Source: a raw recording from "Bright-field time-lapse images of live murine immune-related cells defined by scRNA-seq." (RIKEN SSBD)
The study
Single live mouse cells were filmed in bright field, then isolated by an automated cell picker and profiled by single-cell RNA sequencing, which gave each cell its type. One set covers three cell lines (T cell, leukemia, hematopoietic progenitor); another covers primary blood CD4+ T, CD8+ T and B cells.

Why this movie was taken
It is one of many recordings in a collection pairing live-cell images with sequencing-defined types, and was not chosen for any event. It shows one cell assigned to the hematopoietic progenitor line, imaged in a mixture of the three lines (inferred from the file name). No treatment, stimulus or control is recorded; medium, temperature and substrate are unknown. Greyscale transmitted light, Nikon Ti2-E inverted microscope, 20x objective, one focal plane; brightness is optical contrast and depends on focus, not a reporter. 30 frames, 1 min apart, 0 to 29 min, none dropped or averaged. The field is 32 x 32 µm, enlarged 4x to 0.08 µm per pixel, with fixed contrast. The crop appears re-centred on the cell in each frame (inferred), so travel across the dish cannot be read.

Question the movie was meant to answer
What do the outline, shape and internal texture of this cell look like over 29 min, and do they change?

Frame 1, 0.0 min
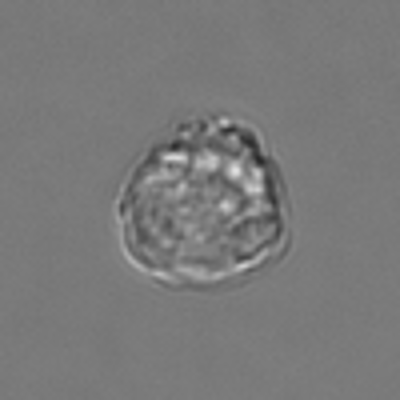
This hematopoietic progenitor is a blood-forming precursor kept as a proliferating line. In cells of this type, a large nucleus usually fills most of the volume, with a thin cytoplasm carrying mitochondria, vesicles and lysosomes. Beneath the membrane, a contractile actin-myosin cortex sets the shape: even tension rounds the cell, while local actin assembly pushes out ruffles, and local weakening or detachment of the cortex lets pressure raise blebs. With no stimulus recorded, the movie samples the cell's spontaneous behaviour, asking whether outline and texture hold or change over 29 minutes, before sequencing gives the cell its type.

At the start the cell is intact and already asymmetric. It is about 13 µm across, and most of its border is a smooth, continuous curve, but one side bears an irregular, knobbly cap a few micrometres wide, probably ruffles or small blebs. Several highly refractile bodies sit just beneath that cap, likely vesicles, lysosomes or lipid droplets, while the finer-textured region toward the smooth side probably includes the nucleus, though no nuclear border is clear. This arrangement suggests front-rear polarity, with the cap as either a leading edge or a trailing uropod. A single frame without travel information cannot decide which, and unlabelled contrast cannot identify the organelles.

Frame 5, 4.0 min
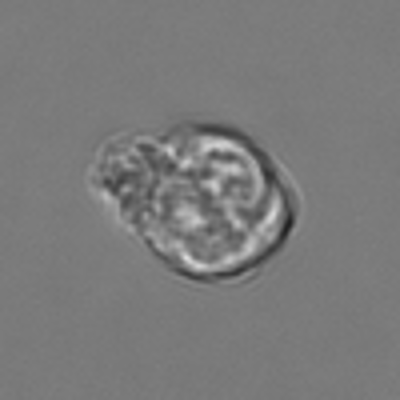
The progenitor strengthens its polarity, gathering its active surface into one large protrusion while the rest of the body rounds up. The knobbly cap stays low through 1 min. By 2 min the cell has elongated and bears a lobe at its tip and a separate ruffled patch along one flank. By 3 min the cap is a broad protrusion set off by a notch, and at 4 min it extends about 5 µm from a smooth body. Its position also shifts around the cell, through either whole-cell rotation or new protrusion growth beside the old.

Local actin assembly probably drives this, with cortical tension rounding the body. In other cells, a single bleb usually inflates within tens of seconds as a smooth, clear dome, so this textured, minutes-long growth better fits ruffling or many small blebs. Leading edge or uropod remains undecided. The refractile bodies no longer cluster beneath the cap, weakening them as a polarity marker, though focus may contribute. A curved internal boundary at 4 min could be a nuclear edge or a membrane fold.

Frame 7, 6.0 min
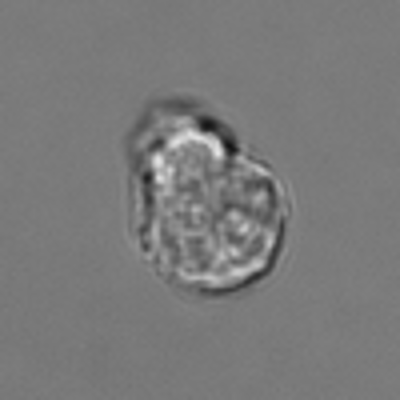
The progenitor shortens and broadens its protrusive end within about a minute. At 5 min the body stretches into an oval and the ruffled tip narrows, making the whole cell about 18 µm long. By 6 min it is nearly 2 µm shorter, with a dome roughly 7 µm wide set off from the body by a notch, and a blurred fringe about 2 µm deep beyond it.

The fringe lies beyond the same broad end and lacks fine texture, so it is probably the ruffled membrane carried out of the focal plane rather than lost. The dome may then be the wide base of the same protrusion, its strong border marking a step in height. Cortical contraction could draw the tip back and pack cytoplasm into that base, although a tilt of the cell would look similar. The interior of the dome is almost as granular as the body, which argues against a newly inflated, clear bleb. The notch may mark local contraction.

The curved boundary seen at 4 min, if it is the same structure, meets a shoulder in the outline at 5 min, which favours a membrane fold or shallow bleb over a nuclear edge. Protrusive activity stays at broadly the same end, so polarity persists while its form changes.

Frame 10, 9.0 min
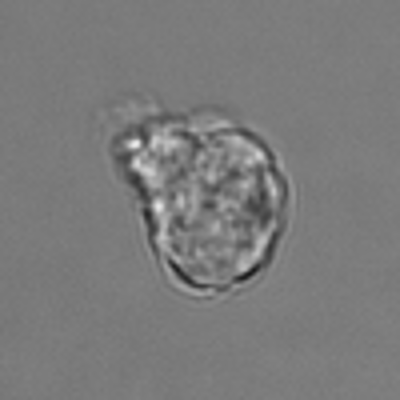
The progenitor keeps its protrusion while roughening it and, at the protrusion's shoulder, briefly raises what is probably a true bleb. At 7 min the lobe is still set off by the notch, but its edge has turned knobbly. By 8 min it is a coarsely granular extension with a blurred, out-of-focus fringe, and the whole cell is about 1 µm longer than at 7 min, so the protrusion has not been withdrawn. Where the notch was, a smooth, clear crescent about 6 µm long and 2 µm deep now separates the outline from an inner curved boundary, with about half the textural contrast of the body.

Such an organelle-poor pocket is expected where membrane detaches from the cortex and fluid enters ahead of organelles, making this a stronger bleb candidate than the granular dome at 6 min. In migrating Dictyostelium, blebs form preferentially at concave parts of the surface (PMC5532237), and a notch is such a place. By 9 min granular cytoplasm reaches the border there, with only a faint rim beyond it, suggesting retraction or refilling after a new cortex forms; a focus shift could contribute.

The protrusion is now a compact knob holding refractile bodies on a tapering flank, with a faint fringe still beyond it. This resembles a uropod, but without travel information that remains a guess. The opposite side stays smooth, so polarity persists.

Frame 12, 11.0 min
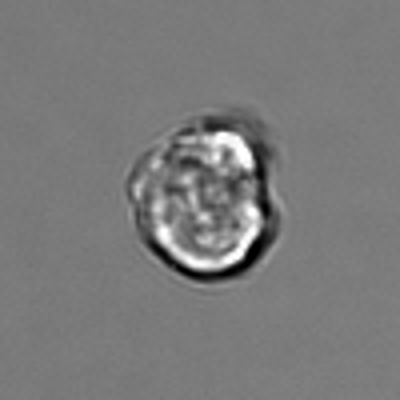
The progenitor briefly deforms over much of its surface, then pulls back into a compact, rounded form. At 10 min the knob has given way to a broad lobe about 6 µm wide, set off by a notch. The formerly smooth opposite side now bears pointed corners with a shallow concave edge between them. Local actin-based protrusion or points of attachment could hold such corners out, whereas pressure alone would favour rounded blebs.

By 11 min the lobe is largely withdrawn or tilted out of the focal plane, and the corners are gone, leaving low bulges on both flanks. Renewed cortical contraction, perhaps with loss of attachment, probably rounds the cell. The much stronger border contrast fits a taller, steeper-sided cell, but a focus shift could produce it too.

Rapid replacement of the knob weakens the idea of a stable uropod, and activity opposite it shows that the earlier polarity is not fixed.

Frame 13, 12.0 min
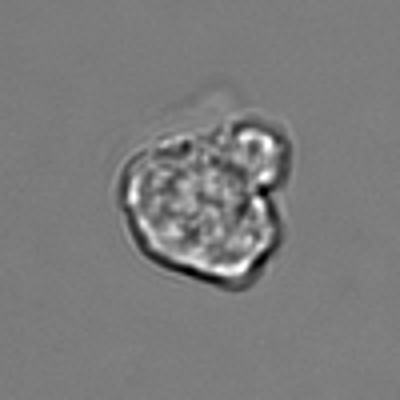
The progenitor leaves its rounded state within a minute, pushing out a compact lobe and becoming angular again. The lobe is about 5 µm across and meets the body at a sharp cleft, where a local band of cortical contraction, or simply a membrane fold, could pinch its base. Its bright margin and dark inner spot resemble those of the cap on the same side at 11 min, so it may be that cap bulging outward, or a lobe that had been tilted over the body and has now swung into view. Its granular contents argue against a newly inflated, clear bleb.

Beside it, a faint veil reaches about 4 µm beyond the border, probably a thin, out-of-focus membrane sheet, which would fit actin-driven ruffling or a remnant of the earlier protrusion. The opposite side flattens and regains a blunt corner, consistent with renewed local protrusion or attachment. The rounding at 11 min was therefore a brief phase. The lobe now points roughly 70° around the cell from the one at 10 min, so either the whole cell has turned or protrusion has shifted to a new site; the cell is still one-sided, but not clearly along its original axis.

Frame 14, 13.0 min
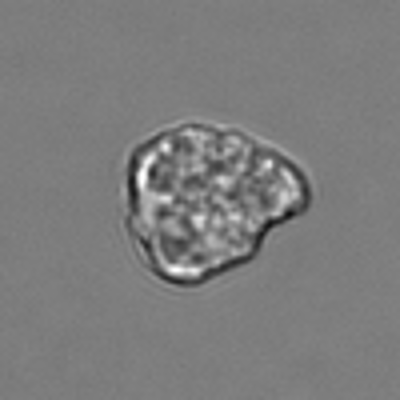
The progenitor merges its pinched lobe back into the body, turning it into a broad, tapering extension. The sharp cleft at 12 min opens into a shallow concave step, and granular cytoplasm now runs without a break from body to tip, with the cell about 15 µm along this axis. Relaxation of local contraction at the base, or unfolding of a membrane crease, could do this. Either way, the cleft was not a lasting constriction. Because a turn of the cell could also open it to view, the lobe's growth cannot be measured.

The veil beside the lobe is gone, so it was withdrawn, folded back or left the focal plane. On the opposite flank, a doubled outline about 1 µm wide suggests a small membrane fold or shallow bleb. The border is thinner and the interior more sharply granular, which would fit a flatter, more spread cell, although focus could contribute. The extension has moved further around the cell and now points about 100° from the lobe of 10 min. One side still dominates, but its direction is not fixed, through whole-cell turning or replacement of one protrusion by another.

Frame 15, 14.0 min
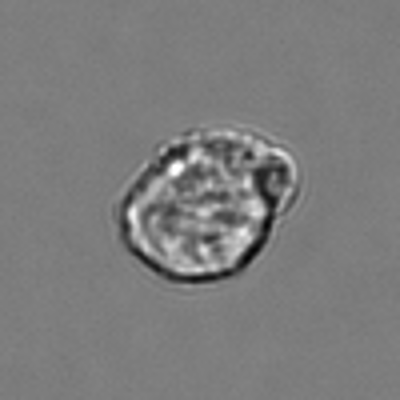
The progenitor contracts back toward a rounded body and reduces its broad extension to a small cap, so the merger seen at 13 min lasted only about a minute. The concave step has filled out into a smooth, convex side, and the doubled outline on the opposite flank is gone, as expected if cortical tension has risen and pulled the surface taut. The remaining cap is about 3 µm by 5 µm and is again set off by a sharp boundary.

The cap's margin is bright while the body's border is dark, so the cap probably lies at a different height. Part of the apparent withdrawal may therefore be the lobe tilting out of the focal plane. The similar cap at 11 and 12 min suggests one lobe that repeatedly folds and unfolds, though a new one could form in the same place.

From the cap, a finely beaded border runs along the adjoining flank, probably small ruffles or blebs. Surface activity therefore still favours this end, while the far side is smooth.

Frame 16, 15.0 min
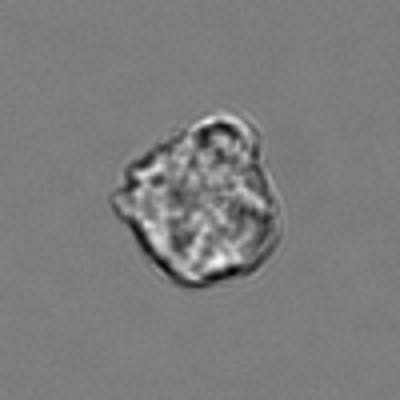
The progenitor loses its rounded form within a minute and deforms at several places, so the contraction at 14 min was another brief phase. A dome about 5 µm wide now sits about 50° around the cell from the earlier cap, where the beaded flank was. Its bright margin resembles the cap's, but its granular interior runs into the body without a sharp cleft. The same lobe may have been carried around by cell rotation. Alternatively, the old cap was resorbed while the beaded flank grew a new one; frames a minute apart cannot separate these.

Elsewhere the smooth outline has become angular, with a small pointed projection about 1 µm long beside a ragged flank and a shallow dent on the far side. Local actin assembly or attachment probably supports the point, since pressure alone would round it. The paler bulge next to the dent could be a shallow bleb or thin spread margin. Activity is now less confined to one end, weakening the case for a fixed polarity axis.

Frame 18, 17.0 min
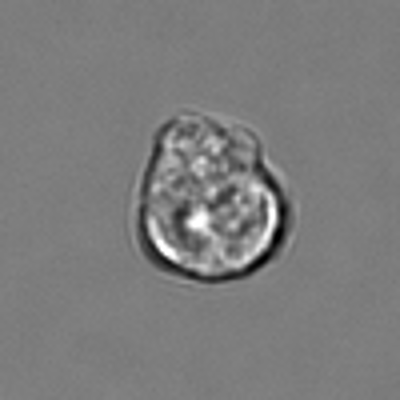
The progenitor pulls in its scattered deformations, then rebuilds a two-part shape with a rounded body and one broad active end. By 16 min the dome and pointed projection are gone and the cell is a compact oval, probably through renewed cortical contraction and loss of any attachment. Its active end and adjoining flank stay finely beaded, consistent with many small ruffles or blebs rather than one large lobe.

By 17 min the beading has given way to a granular extension that merges with the body, as if cytoplasm has moved into it. Beside it, a pale, smooth-edged dome about 3 µm wide has few granules, so it is probably a small bleb, though a thin membrane fold could look similar.

The opposite side is smooth and rounded again, so the loss of polarity suggested at 15 min was at most transient. The strong border there fits a taller body, but it and the new central bright spot may partly reflect focus; the spot could also be a vesicle or droplet.

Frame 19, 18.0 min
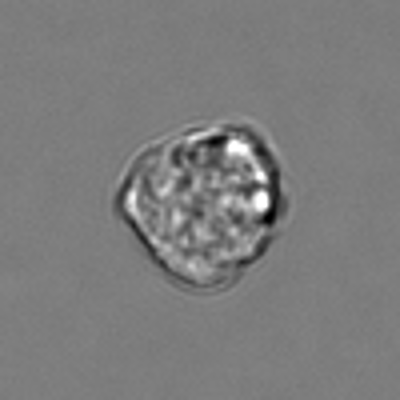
The progenitor takes in its broad extension and small pale dome, losing the two-part shape within a minute and becoming one compact but angular cell about 13 µm across. Contraction at the active end could return cytoplasm to the body. However, cortical tension alone should round the cell, so the new blunt corner, with nearly straight borders on either side, suggests local protrusion or attachment. A turn of the cell could also hide the extension.

At the formerly smooth end, a pale, thin-edged bulge meets the flank at a notch, probably a shallow bleb or thin membrane margin. The thinner border there would fit a flatter edge, although focus may contribute. Highly refractile spots now lie beneath another side; they could be vesicles, droplets or membrane folds, and the central spot at 17 min cannot be traced to them. The polarity restored at 17 min was therefore brief, and no single active end now stands out.

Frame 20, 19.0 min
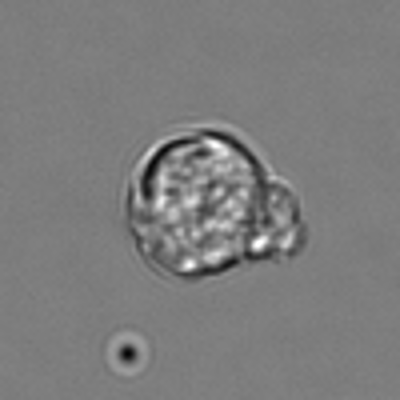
The progenitor re-establishes a two-part shape within a minute, rounding its body to about 11 by 12 µm and putting out a granular lobe about 3.5 µm long and 7 µm wide. The blunt corner and straight borders of 18 min are gone, as expected if cortical tension has risen across the body. That contraction could also push cytoplasm into the lobe, with local actin assembly shaping its knobbly end.

The lobe emerges on the side that held the highly refractile spots, and a bright spot now sits at its base. Those spots may therefore have been the lobe folded over the body, so the polarity I described as lost at 18 min may only have been hidden. New growth there remains possible.

On the opposite flank, a smooth, nearly granule-free crescent about 1 µm deep lies outside a sharp inner arc. It is probably a shallow bleb, though a membrane fold or an edge at another height could look alike.

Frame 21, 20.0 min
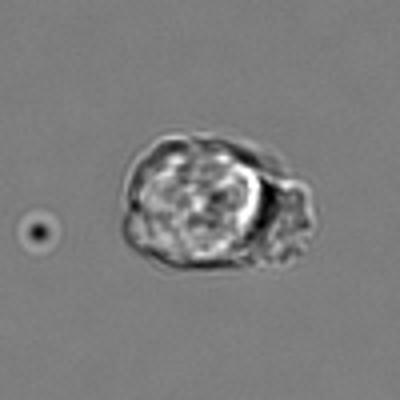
The progenitor keeps the two-part shape regained at 19 min and draws it out along the same axis. The whole cell is now about 15 µm long and 11 µm wide, with the lobe extending roughly 4 µm. The lobe's edge has turned from rounded to ragged and its interior is finely mottled, so local actin assembly is probably ruffling it; a pressure-inflated bleb should be smoother.

A strong paired bright-dark arc now marks the lobe's base, suggesting a steep step from a thick, rounded body to a thinner lobe. A membrane fold or a local contractile band could also produce it, and focus affects its strength. On one flank the notch has filled in, so the two parts are not pinched apart all the way round.

At the opposite end, the sharp inner arc has broken up and a small bulge bordered by a notch has appeared, probably a shallow bleb or fold. Main protrusive activity therefore stays at one end, but leading edge or uropod remains undecided.

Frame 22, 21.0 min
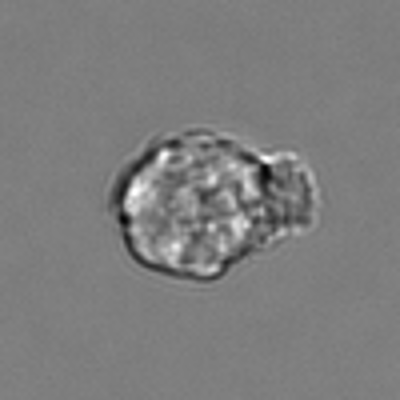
The progenitor keeps its lobe for a third consecutive frame and joins it more openly to the body. The strong arc across the base at 20 min has mostly gone, leaving a dark notch on one flank, while granular texture runs from body to lobe on the other. Relaxation of a local contractile band, or unfolding of a membrane crease, could do this, though a focus change would also weaken the arc. Either way, the two parts are not lastingly pinched apart.

The lobe is still about 4 µm long, but its end is blunter and less ragged, so its membrane is being reshaped without clear net growth. It has swung slightly around the body, by cell rotation or uneven growth.

The body rounds to about 12 µm, and the bulge at its far end merges into a smooth border. A new low, clear blister about 3 µm wide on one flank is probably a shallow bleb or fold; on the other, a blunt bulge ends at a step. Minor surface activity thus moves around the body while the main lobe persists.

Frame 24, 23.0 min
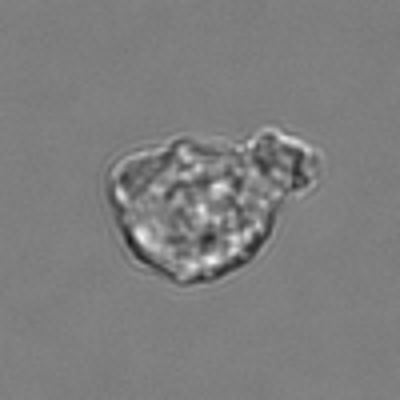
The progenitor keeps its main lobe for a fifth consecutive frame while opening a second active site on the far side of the body. By 22 min the lobe has swung roughly 15-20° around a still-rounded body and become ragged and tapered, with a dark notch at its base. By 23 min it is a blunt knob about 4 by 5 µm, and granular texture again runs into the body. Such persistence through reshaping suggests a durable protrusive domain, although whole-cell rotation could cause the swing.

About 120° from the lobe, the cell raises a smooth, nearly granule-free pocket about 5 µm long and 2-3 µm deep between 22 and 23 min. Membrane detachment and fluid inflow probably make this a bleb, but its rather straight edges would also fit a thin actin-rich sheet. Beside it, a small knob and concave margin, with a blunt corner on the opposite flank, suggest uneven cortical tension or local attachment rather than uniform contraction.

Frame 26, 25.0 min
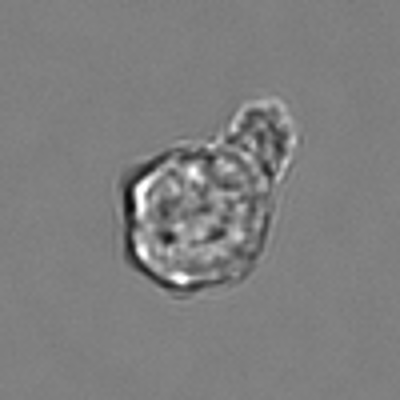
The progenitor rounds up its body while keeping its lobe for a seventh consecutive frame, so contraction of the body and persistence of the protrusion now look partly independent. By 24 min the clear pocket, small knob and blunt corner of 23 min are gone, leaving a body about 11 µm across. A pocket lost within a minute fits a bleb retracting or refilling as its cortex re-forms, although a thin sheet could also fold back that quickly.

The lobe stays about 5 µm long but swings nearly 20° one way by 24 min, then about 40° back by 25 min. This reversal argues against steady cell rotation; the lobe may flex at its base, or the cell may rock. At 25 min the body's curved border runs across that base, restoring a neck, probably through local contraction or a fold.

The opposite side becomes faceted at 25 min, perhaps through attachment or uneven cortical tension. The neck and persistence resemble a uropod, but without travel information that remains a guess.

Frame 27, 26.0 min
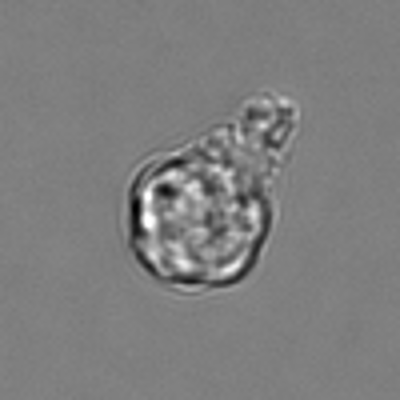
The progenitor opens the neck seen at 25 min and turns its lobe into a tapering, tail-like extension, now in its eighth consecutive frame. The curved border across the base has gone. Granular texture runs from a root about 7 µm wide to a tip about 4 µm wide that ends in small rounded knobs. The tip reaches about 7 µm beyond the body, up from about 5 µm, but the whole cell lengthens by less than 0.5 µm, so most of the gain probably comes from the body yielding at the base as local contraction relaxes or a fold opens.

Beaded flanks suggest many small ruffles or blebs rather than one pressure-inflated bleb. The axis barely turns, so the earlier swinging has paused.

The body's facets soften, consistent with contraction or lost attachment, while a clear crescent about 1 µm deep on one flank may be a shallow bleb or fold. The tapered shape still resembles a uropod, but without travel information that remains a guess.

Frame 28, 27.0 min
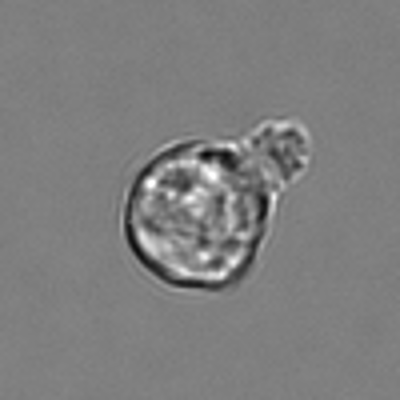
The progenitor draws its tapering tail back into a compact knob, now in its ninth consecutive frame, as the body rounds to about 12 µm. The root narrows from about 7 to 5 µm, and the tip's reach falls from about 7 to 5 µm. The whole cell shortens by only about 1 µm, so much of the apparent loss is the tapered base becoming part of the rounded body. Rising cortical tension could do this, perhaps with a local contractile band at the root.

Granular texture still crosses the neck without a sharp arc, so the knob remains broadly connected to the body. Dark patches on both shoulders fit a surface that curves steeply inward there, though folds or focus could add to them. The knob also swings about 15°, so the pause in its motion was brief.

The beaded flanks have smoothed, leaving granularity mainly in the knob. One blunt corner persists on the far side, so contraction or attachment remains uneven. Repeated necking and opening favours one flexible, durable protrusion, but still does not establish a uropod.

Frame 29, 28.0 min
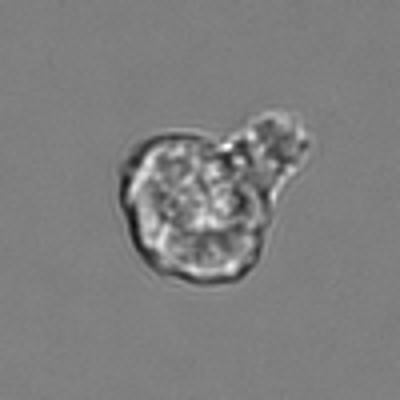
The progenitor reopens the neck of its protrusion, now in its tenth consecutive frame, and its body loses the even rounding of 27 min. The root widens from about 5 to 6 µm and the knob becomes a stubby extension reaching about 6 µm, yet the whole cell hardly lengthens. As at 26 min, the base is therefore probably yielding as local contraction relaxes or a fold opens, with little net outgrowth.

The dark shoulder patch on one side of the neck breaks into several small refractile spots, which could be vesicles moving into the root, small membrane folds or newly focused granules. The far border becomes gently scalloped, and a low bulge about 1 µm deep lies outside a bright inner band on one flank. Uneven cortical tension, with a shallow bleb or fold, could explain both.

A curved boundary now separates coarse granules from a smoother region away from the protrusion. It might be a nuclear edge, but a fold or focus shift could look alike.

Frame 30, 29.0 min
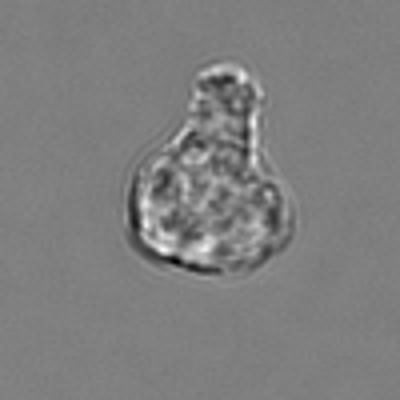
The progenitor draws its protrusion into a longer, straighter extension, now in its eleventh consecutive frame, while swinging it about 45° around the body. It reaches about 8 µm beyond the shoulders, up from 6 µm, yet the whole cell stays near 16-17 µm long. The body instead shortens along that axis to about 10 µm and widens to 13 µm, so cytoplasm is probably being redistributed, perhaps through uneven cortical contraction. The smooth, straight flank suggests taut membrane, and the rounded tip is less ragged. Base flexing, whole-cell turning or tilt could explain the swing.

A pale margin 1-1.5 µm deep beside the body is probably a shallow bleb or fold. The curved boundary of 28 min is no longer recognizable, weakening its reading as a nuclear edge, though focus may contribute.

Over 29 minutes, the cell stays intact without visible division while reshaping within minutes. Its late protrusion is durable but mobile; whether it leads or trails remains unresolved.

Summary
A blood progenitor's shape reflects a balance between its contractile actin-myosin cortex, which rounds it, and local actin assembly or membrane detachment, which pushes the surface out. This is known from other cells; no molecule was labelled here.

The cell starts about 13 µm across, with a knobbly cap on one side (0 min). From 2 to 10 min a protrusion extends from broadly that end in every frame, repeatedly reshaped, and the cell is about 16-18 µm long. At 11 min it rounds up. Until 18 min it stays compact, mostly 14-15 µm in longest dimension, with lower, short-lived lobes such as the pinched one at 12 min, probably as cortical tension rises and falls. Between 10 and 13 min the main protrusion also shifts about 100° around the cell, by turning or regrowth.

From 19 min a lobe is again visible in every frame. It swings, its neck narrows and opens, and by 29 min it reaches about 8 µm beyond a body about 13 µm wide. Smooth, clear pockets, probably blebs, appear beside the protrusion at 8 min and far from it at 23 min, and are each gone a minute later. The cell stays intact, with no visible division. Whether the lobe leads or trails is unknown.

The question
The movie answers clearly for outline and shape, and partly for internal texture. The outline is mostly a smooth body with one ruffled or lobed region, and it changes substantially from minute to minute: capped at 0 min, pinched at 12, compact but angular at 18, knobbed with a clear pocket at 23, and drawn out to about 17 µm at 29.

The interior stays granular throughout, but its refractile spots rearrange: clustered beneath the cap at 0 min, along one border at 18, scattered at 23. Granular contrast is generally stronger after 10 min, which may be focus or cell height. A single focal plane cannot separate organelle movement from tilt or focus, and no nuclear border persists. Three other cells assigned to this line differ: one stays nearly round, one is rounded with low knobs, and one becomes elongated and many-lobed. A large mobile lobe is therefore not a constant feature of the line.

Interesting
1. Two long lobed periods, 2-10 and 19-29 min, flank a more compact one. The cell may lose and rebuild its polarity. The late lobe's persistence is fairly certain; a change of state is not, since a lobe may have been folded over the body in between. Uncropped tracking with actin and uropod markers would test whether it leads or trails; in human CD34-positive cells, CD44 and moesin mark the uropod and actin the leading edge (PMC2794375).

2. The lobe's neck opens and narrows from 25 to 28 min, while its reach changes more than whole-cell length. A local contractile band may be passing cytoplasm between body and lobe. Confidence is moderate to low, because folding or tilt could look alike. Fast 3D imaging of a myosin reporter, with and without myosin inhibition, would test this.

3. The clear pocket at 8 min fills a notch at the protrusion's shoulder, and the one at 23 min lies about 120° from the lobe, suggesting local cortical weakness at separate sites. Blebs are likely at 8 min, less certain at 23, where a thin sheet also fits. Membrane and actin imaging every second would show whether membrane expands before actin arrives.

